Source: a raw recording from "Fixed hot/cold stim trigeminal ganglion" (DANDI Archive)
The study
Larval zebrafish are imaged by two-photon microscopy while flowing water is warmed and cooled in a fixed sequence, to ask how neurons respond to hot and cold. The trigeminal ganglion holds the somatosensory neurons of the head.

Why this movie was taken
It is one of many, with several planes per fish, each with its own run; not chosen for what it shows. Fish 98, 6 days old, nac -/-, Elavl3-H2B:GCaMP6s: neuronal nuclei brighten as calcium rises. One plane (index 4) aimed at the trigeminal ganglion; neighbouring brain and ganglia may be in view. Single panel, 0-1073 s, 198 frames, 5.4 s averaged each, so brief events are blurred. Pixels 0.434 µm (field about 167 µm); fixed contrast, gamma 0.75, smoothed. Motion and bleaching are uncorrected; sideways or depth shifts can mimic activity. Water: 24.4 °C at 0 s, 19.1 at 80 s, 24.5 at 107 s, 29.4 at 176 s, 27.9 at 195 s, 32.5 at 228 s, 30.1 at 328 s, 18.4 at 417 s, held near 18 to 497 s, 24.2 at 549 s, 24.6 at 623 s, 29.8 at 660 s, near 30 to 756 s, 25.2 at 809 s, 24.1 at 870 s, 18.3 at 923 s, held to 970 s, 28.2 at 1008 s, 25.3 at 1052 s, 30.0 at 1073 s.

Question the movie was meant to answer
Does fluorescence of nuclei in this plane change with water temperature, and if so, which nuclei and when?

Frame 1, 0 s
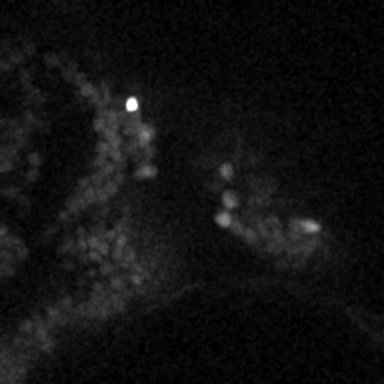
Trigeminal neurons carry touch, temperature and irritant signals from the skin of the head: their peripheral endings branch in the skin and their central axons enter the hindbrain. In earlier larval zebrafish work, warming excited some of these neurons through heat-gated channels such as TRPV1, while others signalled cooling, and hindbrain circuits turned this input into swimming. Here the water will pass through cooling and warming between about 18 and 32 °C, and H2B:GCaMP6s will report each neuron's calcium inside its nucleus, a slow proxy for firing.

The fish is at 24.4 °C, before the first cooling. Small, crowded, dim nuclei form bands that are probably brain. Lateral to them, separated by a dark gap, a looser group is the likeliest ganglion: three well-separated nuclei lead into a dimmer cluster with a brighter one at its far edge. A few bright nuclei also lie against the brain's edge, including one that saturates the display; whether they are brain or ganglion cells is unclear.

These bright nuclei may hold high resting calcium, as tonically firing neurons would, or simply more indicator; the saturated one could also be an unhealthy cell. One frame cannot separate these. A thermal response should follow the water temperature in individual nuclei, whereas tissue movement should alter neighbours together.

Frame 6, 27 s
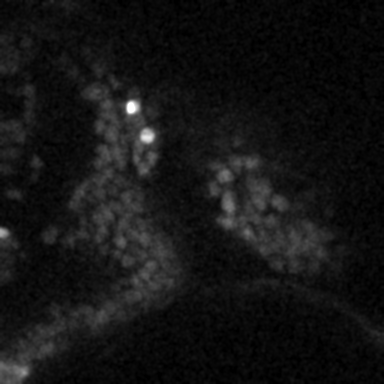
The fish's head tissue shifts in depth relative to the imaging plane, so most of this change is probably different cells entering focus rather than neurons responding to water temperature. The lateral cluster fills with previously unseen nuclei while its bright far-edge nucleus fades out by 22 s. Over the same seconds, brain bands change outline and more of their nuclei resolve. Calcium could brighten or dim single nuclei, but would not redraw both tissues together. Most of the shift occurs by 16 s, suggesting that the preparation is settling.

The likely ganglion now appears as a compact group of several dozen neurons, so the sparse chain described at 0 s was only a partial slice. Beside the brain, the nucleus next to the saturated one brightens until about 16 s, then holds. Activity is possible, but its neighbours change focus with it. The frames after about 20 s therefore give a safer baseline for the cooling response.

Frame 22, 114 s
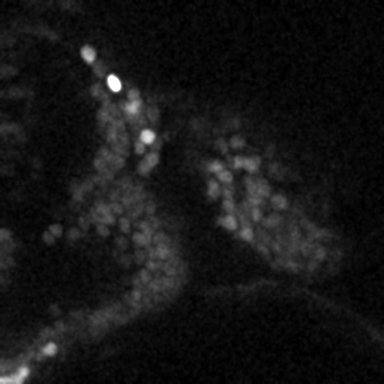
The first cooling, to 19.1 °C at 80 s, evokes no shared calcium rise in the ganglion or brain; most nuclei keep their baseline brightness. Two single neurons are candidates for responses. A small nucleus in the group beside the brain, just below the second bright cell, stands out around the coldest point (71-87 s) and has faded by 98 s. At 98 s, during rewarming, one nucleus at the ganglion's lower edge brightens while its neighbours do not. Cold-driven and rewarming-driven firing would fit, but so would spontaneous firing or a slight focus change, and each was seen only once.

Between 98 and 114 s the tissue shifts in depth again. New bright nuclei, one saturated, appear along the brain's edge, the formerly saturated one dims, and brain and ganglion both show altered sets of cells. Thus the preparation had not settled, as I suggested at 27 s: that baseline lasts only to about 98 s. Whether the fish moved or the mount drifted is unclear.

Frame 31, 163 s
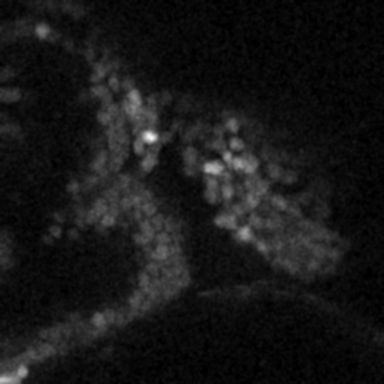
No ganglion-wide calcium response accompanies the interval leading to the first warming peak (24.5 °C at 107 s, 29.4 °C at 176 s), but single neurons change. One elongated ganglion nucleus beside the bright upper group brightens by 142 s, peaks at 147 s and is dim at 153 s, while its neighbours change less. A brief burst would fit, warming-driven or spontaneous. A top-edge nucleus bright at 131 s is less convincing, since focus changes around it.

The saturated nucleus on the brain's edge is dim by 131 s. At 147-153 s the nearby cells again look much as they did at 114 s, and a similarly shaped nucleus occupies its place but stays dim. I therefore now suspect that its 114 s brightness was partly a calcium transient, perhaps linked to rewarming, and not only the depth shift.

By 163 s the plane has moved again: more neurons enter at the ganglion's brain-facing side, and the brain's edge shows different cells, so its apparent brightening is not safe evidence of warmth sensing.

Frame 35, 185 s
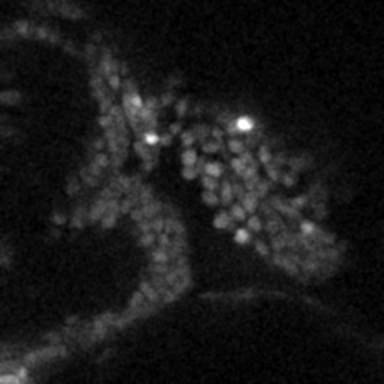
One ganglion neuron at the brain-facing edge fires a clear calcium transient as the water nears its 29.4 °C peak at 176 s. Its nucleus is dim at 163 s, saturates the display at 169 s, then fades stepwise until at 185 s it is only slightly brighter than its neighbours. It stays sharply in focus while it dims, so a fast rise and slow decay, as expected of nuclear GCaMP6s after a burst, explains this better than movement. Warming probably drove it, but touch, flow or spontaneous firing also fit a single event; most ganglion neurons do not join in.

A top-edge nucleus brightens from 174 s and saturates by 185 s, as the water begins to cool, and a nucleus in the far part of the ganglion brightens more modestly from 180 s. Over those frames more ganglion nuclei resolve and brain outlines change, so the plane is drifting in depth. The top-edge cell's rise far exceeds its neighbours', suggesting activity, but entry into focus may contribute to both.

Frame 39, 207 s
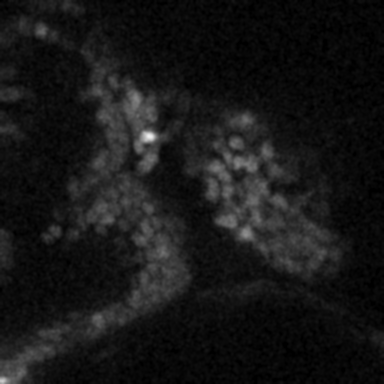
A second ganglion neuron, on the outer edge below the top-edge cell, probably fires while the water cools slightly from 29.4 to 27.9 °C (176-195 s). Its nucleus is modest at 185 s, brightens by 191 s, peaks near 196 s and is dim again at 207 s. Its rise outpaces nearby nuclei, which favours calcium over focus. Small-cooling sensitivity would fit, but so would a delayed response to the earlier warming, or spontaneous firing.

The top-edge neuron stays saturated to 191 s, then fades to a faint blur by 207 s. Calcium decay probably contributes, but the upper brain-facing ganglion neurons vanish over the same frames and brain outlines change, so the plane has moved in depth again and the time course of decay cannot be trusted. The modest brightening in the far ganglion is also gone by 202 s.

With rewarming under way since 195 s, the ganglion shows no shared rise by 207 s, although cells that left focus can no longer be judged.

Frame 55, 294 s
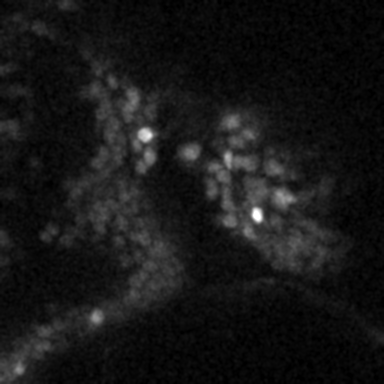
Several ganglion neurons respond in sequence during the climb to 32.5 °C (195-228 s), the strongest evidence for heat signalling so far. One central neuron saturates first, at 212 s and about 31 °C. By 218-223 s an elongated outer nucleus, the upper nucleus that flared at 147 s and a cluster in the far part have risen together, and a brain-facing nucleus follows, saturated at 229-245 s. Neighbouring nuclei keep their shapes, so focus alone cannot explain it. The central and far cells fade by 234 s, while the outer one dims at 229 s and fires again until 245 s. These staggered times suggest different thresholds or adaptation.

Nuclei along the brain's edge also light up, some by 218-223 s and others at 234 s, and most fade by about 256 s. They may be central neurons driven by this input or by swimming.

The central neuron saturates again at 272-283 s and at 294 s, with the water held near 31 °C. Heat-sustained bursting or spontaneous firing would fit; renewed warming would not. At 294 s a large nucleus appears between brain and ganglion within a single frame while nearby outlines hold, so it is probably firing. It lies within about 2 µm of the neuron that fired at 169 s.

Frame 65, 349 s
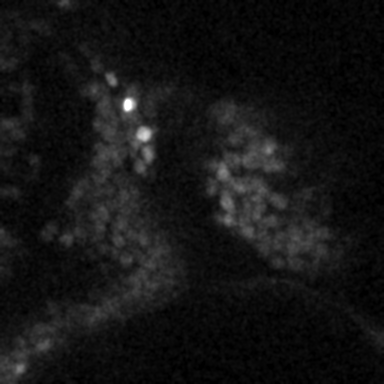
One central ganglion neuron, the one that saturated at 212 and 272-283 s, keeps firing in bursts through the warm period. Its nucleus is saturated at 294-305 s, dims at 310-316 s, saturates again at 321-332 s and fades at 338 s, ten seconds after the steep cooling from 30.1 °C began. Its neighbours hold their outlines through most of this, so this is calcium, and repeated bursting without renewed warming suggests sustained heat drive, though spontaneous rhythm remains possible. A second neuron nearby joins only at 305-316 s. Beside the brain, the nucleus below the steadily bright one also rises and falls, without matching the central neuron's timing.

By 349 s the ganglion shows different nuclei, so the central neuron's disappearance cannot be credited to cooling. A brain-edge nucleus saturates from 343 s, while the bright cell below it stays steady. It occupies the place of the nucleus that was already saturated at 24 °C in the first 100 s, and the plane is now drifting back toward that depth, so refocusing could explain much of this without a cooling response.

The large nucleus between brain and ganglion fades by 310 s while nearby outlines hold, as a decaying calcium transient would.

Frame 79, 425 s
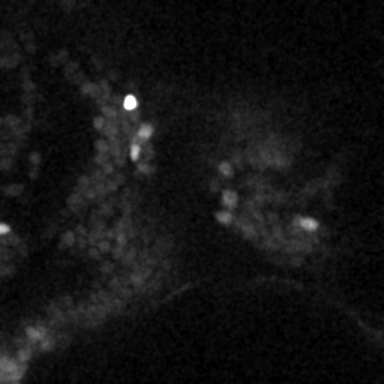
Cooling from about 30 to 18.4 °C (328-417 s) brings ganglion neurons into activity one at a time, not together. A brain-facing neuron is only an outline at 359 s, saturates at 365-370 s near 25 °C and fades by about 392 s. A lower-edge neuron rises at 381 s, peaks at 392 s near 22 °C and is gone by 408 s. It sits where a neuron flared at 98 s, during rewarming through about 23 °C, so the direction of the temperature change may not be what drives it. Neighbours of both keep their positions and change less, so these are calcium transients; cooling thresholds would fit, but so would spontaneous bursts. The far-edge neuron then appears within one frame at 419 s and is brightest at 425 s, also too abruptly for drift.

Beside the brain, the small nucleus below the second bright cell rises from 398 s, near 21 °C, and stays bright to 425 s, near 18 °C. It matches the candidate from 71-87 s, which strengthens its case as a cold-responsive cell. The saturated brain-edge cell stays bright throughout, but it was equally saturated at 24 °C at the start, so this need not mean cool drive.

Meanwhile the plane drifts back toward the depth of 0 s, blurring most ganglion nuclei and leaving the three-cell chain.

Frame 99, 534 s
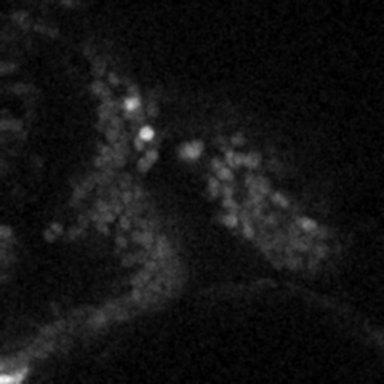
Holding the water near 18 °C does not recruit the ganglion as a group, and the clearest candidate cold response dies away during the hold. Beside the brain, the small nucleus below the second bright cell is brightest near 436 s, has lost more than half its signal by 463 s, brightens weakly again at 474-485 s and is an outline by 501 s. An adapting response to cooling would fit better than a sustained cold signal, although a modest focus change occurs over those same frames.

The ganglion's far-edge neuron fades between 425 and 447 s while the three-cell chain holds its outlines, completing one calcium transient. It then fires strongly a second time, at 523-528 s, as the water rewarms through 21-22 °C, and has half decayed by 534 s. It has now been bright at 24 °C, at 18 °C and during rewarming, so temperature does not account for it simply; touch or spontaneous firing would fit.

The once-saturated brain-edge cell dims at 490-512 s, recovers at 517-528 s and dims again as surrounding outlines change. Its dimming while the water is still cold argues against tonic cool-driven firing. By 534 s a depth shift resolves many ganglion neurons, and the large nucleus between brain and ganglion reappears; whether it is firing cannot yet be separated from focus.

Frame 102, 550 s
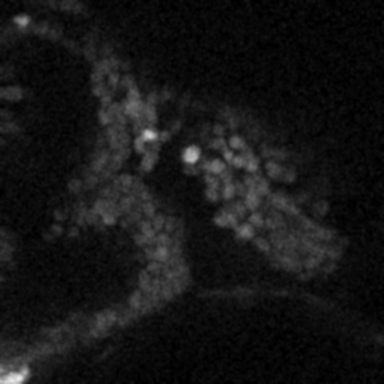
Rewarming from about 18 to 24 °C produces no shared calcium rise in the ganglion that can be separated from a continuing depth shift. Over these 16 s, brain and ganglion change together: more ganglion nuclei resolve at the upper and outer sides, the brain's outline fills in, and the upper bright cell on its edge blurs away. The plane is therefore sampling a different set of neurons, which makes a return-to-baseline comparison unsafe.

The large nucleus between brain and ganglion is the exception that is probably active. It sharpens from a blurred, double-looking shape at 534 s into one compact round nucleus by 545-550 s, and better focus contributes. However, it occupies the place of the neuron that fired at 169 s, and at this depth, just before and 22 s after that burst, it was less than half as bright as now. A calcium rise during rewarming is therefore likely, though one event does not show that warming caused it.

The far-edge neuron loses the rest of its 523 s transient by 545 s. A lower-edge nucleus stands out slightly more at 545-550 s, as does one far along the brain's upper edge; both probably reflect cells entering focus.

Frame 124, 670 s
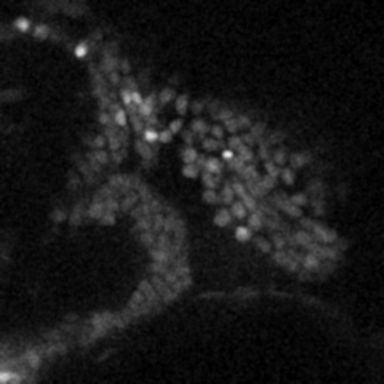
Near-steady 24 °C water does not silence the ganglion, and renewed warming recruits its central neuron again. The upper nucleus near the brain-facing side, where a neuron flared at 147 s and during the first heating, rises from 561 s and saturates at 577-588 s. It dips at 599 and 615 s, then stays mostly bright to 670 s. Because the water held near 24 °C until 623 s, warming cannot have started this; spontaneous firing or touch would fit, and its dips suggest repeated bursts rather than an unhealthy, calcium-loaded cell. Its change from round to elongated and back follows the drifting plane.

The large nucleus between brain and ganglion decays steadily from 550 to 594 s at a nearly constant depth, so its earlier brightness was mainly calcium. It is invisible at 637 s, then abruptly bright at 643-654 s as the water climbs through 27-29 °C, while neighbouring outlines hold: a good warming candidate.

The central neuron that burst repeatedly near 31 °C is inconspicuous at 648 s and saturates at 654-659 s, as the water passes 29 °C. A second heat response in the same place is stronger evidence than either episode alone. A brain-edge nucleus also brightens at 648 s, and another saturates by 670 s. By then a depth shift has filled the ganglion with different nuclei, so any wider heat response remains uncertain.

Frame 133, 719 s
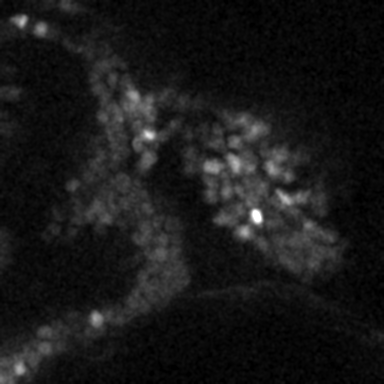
During the hold near 30 °C, ganglion neurons fire in staggered bursts, which strengthens the case for heat signalling beyond the first heating. Two top-edge nuclei brighten at 675 s, and one saturates at 681-686 s. The elongated outer nucleus, active at 218-245 s in the first heating, fires at 675-692 s, dips at 697 s and is bright again at 703-714 s. A nucleus between the centre and the brain-facing side saturates at 708 s and is gone by 719 s; it lies where a neuron fired at 305-316 s. The central neuron, moderately bright at 692-703 s, saturates at 719 s. These cells therefore respond in both heatings. With temperature nearly steady, they probably receive sustained heat drive and burst independently, although touch, flow or spontaneous firing remain possible.

The upper nucleus that was bright at 670 s, apparently the cell active since 561 s, fades by 686 s while nearby outlines hold, as a neuron ending a long active period would.

Between 686 and 697 s the plane shifts slightly, blurring the upper brain-facing neurons. This may contribute to the loss of the brain-edge nucleus that was bright at 670 s and the appearance of others along the lower edge, but the single-cell flares outpace their neighbours.

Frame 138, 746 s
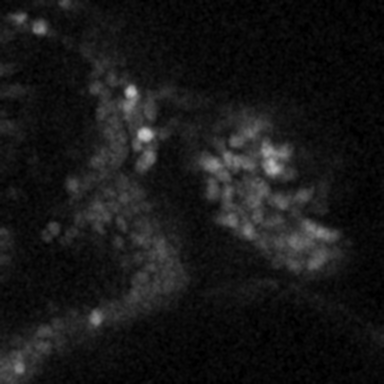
Ganglion neurons keep firing in turn while the water stays near 30 °C, as expected if each neuron bursts independently under sustained heat drive. The central neuron that saturated at 719 s fades by about 735 s. The elongated outer neuron, which has dipped and recovered repeatedly since 675 s, is bright at 724-730 s and dim by 741 s. The upper nucleus near the brain-facing side brightens from 719 s, saturates at 730-735 s and blends into its neighbours by 746 s; it sits where a neuron was active at 147 s, through the first heating and from 561 to 670 s. Surrounding nuclei mostly keep their outlines through 735 s, so these are calcium transients. Repeated bursts without renewed warming support repetitive firing under heat, but the upper neuron was also active near 24 °C, so its rhythm does not require heat.

The far-edge neuron, active earlier at 18 and at 21-22 °C, also brightens at 714 and 735 s, so its firing is not specific to heat. From about 741 s the plane drifts: far ganglion nuclei resolve and the upper bright cell on the brain's edge sharpens. Focus therefore probably contributes to these gains and to the slower brightening of the outer upper group, so they are not safe evidence of recruitment.

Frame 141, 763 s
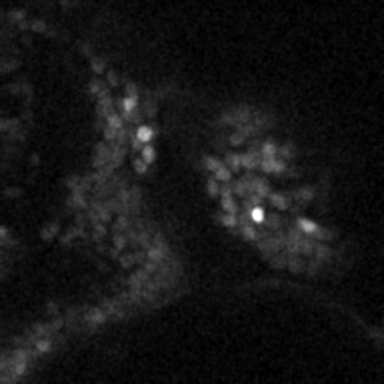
The central ganglion neuron fires another strong calcium transient while the water is still near 30 °C. Its nucleus is inconspicuous at 746 s, saturates by 752 s, looks largest at 757 s and is still saturated at 763 s, while adjoining nuclei keep their places without brightening similarly. It is the neuron that saturated at 212, 272-332, 654-659 and 719 s, so it has now burst several times in each heating. The water had slipped only from 30.5 to 29.9 °C since 738 s, so another heat-driven burst fits best, though a response to this slight cooling, touch or spontaneous firing remains possible. A smaller neighbour toward the brain, where a neuron fired at 305-316 and 708 s, rises modestly to 757 s and fades by 763 s.

The far-edge neuron then brightens abruptly at 763 s, as cooling steepens. It has already fired at 18, 21-22 and 30 °C, so this is better read as one more burst than as a response to cooling.

The broader dimming of the far and upper ganglion is not evidence that heat drive is ending: the upper bright cell beside the brain fades and brain outlines change over the same frames, so the plane is drifting again.

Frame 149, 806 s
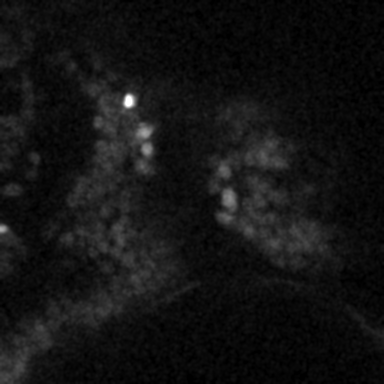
Cooling from about 30 toward 25 °C coincides with the end of the two visible bursts in the ganglion, and no other ganglion neuron flares strongly. The central neuron dims sharply by 768 s and is lost among its neighbours by 779 s; the far-edge neuron stays bright at 768 s and has nearly faded by 779 s. Falling heat drive would fit for the central cell, though so would ordinary calcium decay after single bursts.

The upper neuron on the brain's edge becomes bright instead: dim at 768 s, it saturates by 779 s and remains so at 806 s. The cells just below it change little at onset, so some calcium rise is likely. However, the plane is returning to the depth of 0-100 s and 343-430 s, where a nucleus in this place was saturated whether the water was at 24 or 18 °C. Its reappearance is therefore weak evidence for a cooling response.

Ganglion nuclei progressively blur and the brain-facing chain seen at 0 and 425 s re-emerges for the same reason. Its middle nucleus is slightly brighter by 806 s while the chain cells on either side are not, so a small calcium rise there is possible. Thermal movement of the preparation might return this depth with each cooling.

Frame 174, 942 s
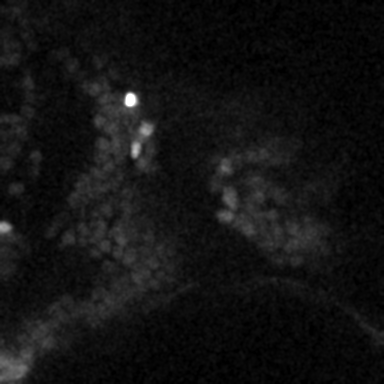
Cooling from 24 to 18 °C (870-923 s) is accompanied by one strong ganglion transient and a later rise beside the brain. The uppermost nucleus of the brain-facing chain is dim at 877 s, saturates at 882-888 s near 23 °C and is faint by 899 s, while its chain neighbours hold; a response to the start of cooling would fit, as would a single spontaneous burst.

Beside the brain, the nucleus below the second bright cell stirs weakly at 893 s, then rises at 926 s, peaks at 931-937 s just as the water reaches 18 °C, and is already declining at 942 s. Depth is steady over these frames. Similar rises began near 20-21 °C at 71 and 398 s, so this third one makes it the best candidate for cold signalling. The round nucleus close beside it, bright to 817 s and faded by 850 s, is a separate cell.

Before this cooling, near-steady 24-25 °C water leaves the ganglion active. A lower-edge neuron flares at 850 s, the central heat-associated neuron saturates at 855-866 s, and the far-edge neuron fires at 861-871 s. This shows that the central neuron does not need hot water, and that it can be seen at this depth.

The saturated brain-edge neuron dims at 871-888 s, through the first part of the cooling, then saturates by 893 s; this timing does not suggest simple cooling drive.

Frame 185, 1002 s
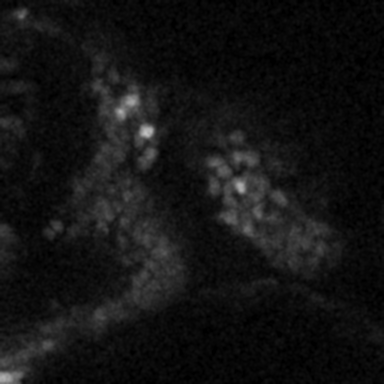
The candidate cold-responsive neuron beside the brain stops responding while the water is still cold. Its nucleus, below the second bright cell, dims by 953 s and is only an outline by 964 s, before rewarming begins at 970 s, while adjacent nuclei largely keep their places. The same happened during the earlier hold near 18 °C (436-463 s), so a transient, adapting response to cooling fits better than a steady cold signal, assuming it is the same cell.

The saturated brain-edge neuron differs: it stays bright through the hold and dims somewhat at 986-991 s as the water warms. It is saturated again at 997 s, near 25 °C, and is lost at 1002 s when the plane jumps. Loss of a cool drive would not bring it back in warmer water, so focus explains its disappearance better.

By 1002 s two nuclei occupy its place and many ganglion nuclei resolve. Similar depth shifts accompanied earlier rewarming, strengthening the thermal-movement idea from 806 s. One ganglion nucleus between the centre and the brain-facing side outshines its neighbours in 27 °C water. It lies where a neuron fired at 305-316 and 708 s, near 30-31 °C, so it may be responding to warmth again.

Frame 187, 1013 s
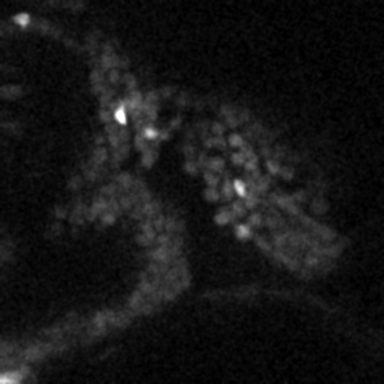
One ganglion neuron between the centre and the brain-facing side fires strongly as the fastest warming of the run brings the water to about 28 °C. Its nucleus, already brighter than its neighbours at 1002 s, saturates by 1008 s while the adjacent nuclei largely keep their places, so a calcium rise explains this better than focus. It occupies the place of the neuron that fired at 305-316 and 708 s and rose modestly at 757 s, all near 30 °C, which supports a repeated warming response, although touch or spontaneous firing is not excluded. It is still bright but declining at 1013 s with the water level near 28 °C, as slow nuclear GCaMP6s decay after a burst at warming onset would allow. A lower-edge neuron brightens later and more modestly, by 1013 s.

On the brain's edge, the lower of the two nuclei seen at 1002 s saturates while the upper one fades into its surroundings. A nucleus in this place also brightened at 659-664 s during the second heating, so it may be a warming-driven cell distinct from the upper one. However, by 1013 s more upper and brain-facing ganglion nuclei resolve and brain outlines change, so continuing depth drift probably contributes there and to the lower-edge rise.

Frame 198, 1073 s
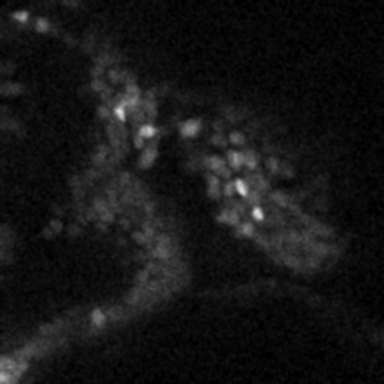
Two ganglion neurons that fired in earlier heatings are active again as the water climbs to 30.0 °C, the clearest repeated heat response so far. The elongated neuron saturated at 1008-1013 s is dim from 1024 s, begins to rise at 1068 s and is bright at 1073 s in the same place. The central neuron, farther out, flared moderately at 1019-1024 s on the 28 °C plateau, fell silent as the water cooled to 25.3 °C (1052 s), and lights up abruptly at 1073 s, near the temperature at which it saturated at 654 s. The plane moved between 1051 and 1062 s, but neighbours mostly hold their outlines from 1062 to 1073 s, favouring calcium.

A large nucleus between brain and ganglion also appears at 1073 s. It lies about 10 µm from the one that appeared at 643 s and close to a nucleus that brightened at 1046-1051 s, so it is probably a different neuron. Two nuclei far along the brain's edge join, one of them where a nucleus brightened at 648 s; they may be central targets.

During cooling, the lower-edge neuron brightens to a peak at 1040-1046 s among stable neighbours; cooling drive or delayed firing would fit. Its later loss coincides with the shift. The saturated brain-edge nucleus stays bright through cooling and dims on rewarming, which weakens my warming-driven reading at 1013 s, although focus contributes to the dimming.

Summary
Trigeminal neurons carry head temperature and touch signals into the hindbrain; H2B:GCaMP6s reports their calcium slowly, after it reaches the nucleus. This ganglion never responded as a whole. Instead, small, changing sets of neurons fired, mostly in warm water. A brain-facing neuron fired at the first warming (169 s). The climb to 32.5 °C recruited a central neuron at 212 s, then upper, outer and far cells (218-223 s) and another brain-facing one (229 s). Near 30 °C, neurons burst in turn (272-332, 654-763 s). The central neuron burst repeatedly in both long heatings and again at 1019-1024 and 1073 s; a neighbour fired at 305-316, 708, 1008 and 1073 s.

Cooling recruited fewer ganglion cells, singly (365, 392, 882 s). Beside the brain, a nucleus brightened near 18-20 °C (71-87, 398-447 and 926-942 s), then dimmed while the water was still cold in the two later episodes. Activity near 24 °C, including the upper neuron from 561 s and the central one at 855-866 s, shows that temperature was not the only drive. The imaged depth itself followed water temperature, here and in two neighbouring planes of this fish, so warm and cold frames sample partly different cells.

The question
Partly yes. Clear ganglion transients were counted at about 11 per minute at or above 28 °C, 4 between 22 and 28 °C and fewer than 1 below 22 °C. Depth inflates this contrast, but within the cold-water depth alone there were 8 in 2.8 min at or above 24 °C and 1 in 3.3 min below 20 °C. The best heat candidates are the central neuron and its neighbour, by repetition in place. A neighbouring plane of the same fish, recorded separately, shows activity in the matching central, outer and far places at 218-240 s. The cold candidate changes with temperature at a nearly fixed depth; whether it is a ganglion cell is unknown. The saturated upper brain-edge cell follows depth rather than temperature, being equally bright at 24 and 18 °C. Neither a reliable count nor thresholds can be given: identities are uncertain, and touch, flow and spontaneous firing were not controlled.

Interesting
1. Ganglion neurons burst asynchronously during steady heat, some repeatedly. Each may generate its own rhythm under sustained heat drive. The bursting is fairly certain, its thermal cause moderately so, because some of the same cells also burst near 24 °C. In other larvae 31.5 °C is only mildly aversive (PMC12633415), so these may be warmth rather than pain signals. Faster volumetric imaging with constant-temperature controls and TRPV1 loss would test it.

2. Beside the brain, one candidate rose in all three coolings and adapted during both long cold holds. It could report the change to cold rather than cold itself. Confidence is moderate for the response and low for its meaning. Depth-tracked imaging with cold steps of different speed and duration would separate the two.

3. The far-edge neuron fired strongly near 18 °C (419 s), during rewarming (523 s), near 29-30 °C (714-768 s) and near 24 °C (861 s). Temperature does not explain it; it may sense touch or flow, or fire spontaneously. The repetition in one place is clear, its cause is not. Brief touches and flow changes at constant temperature would decide.

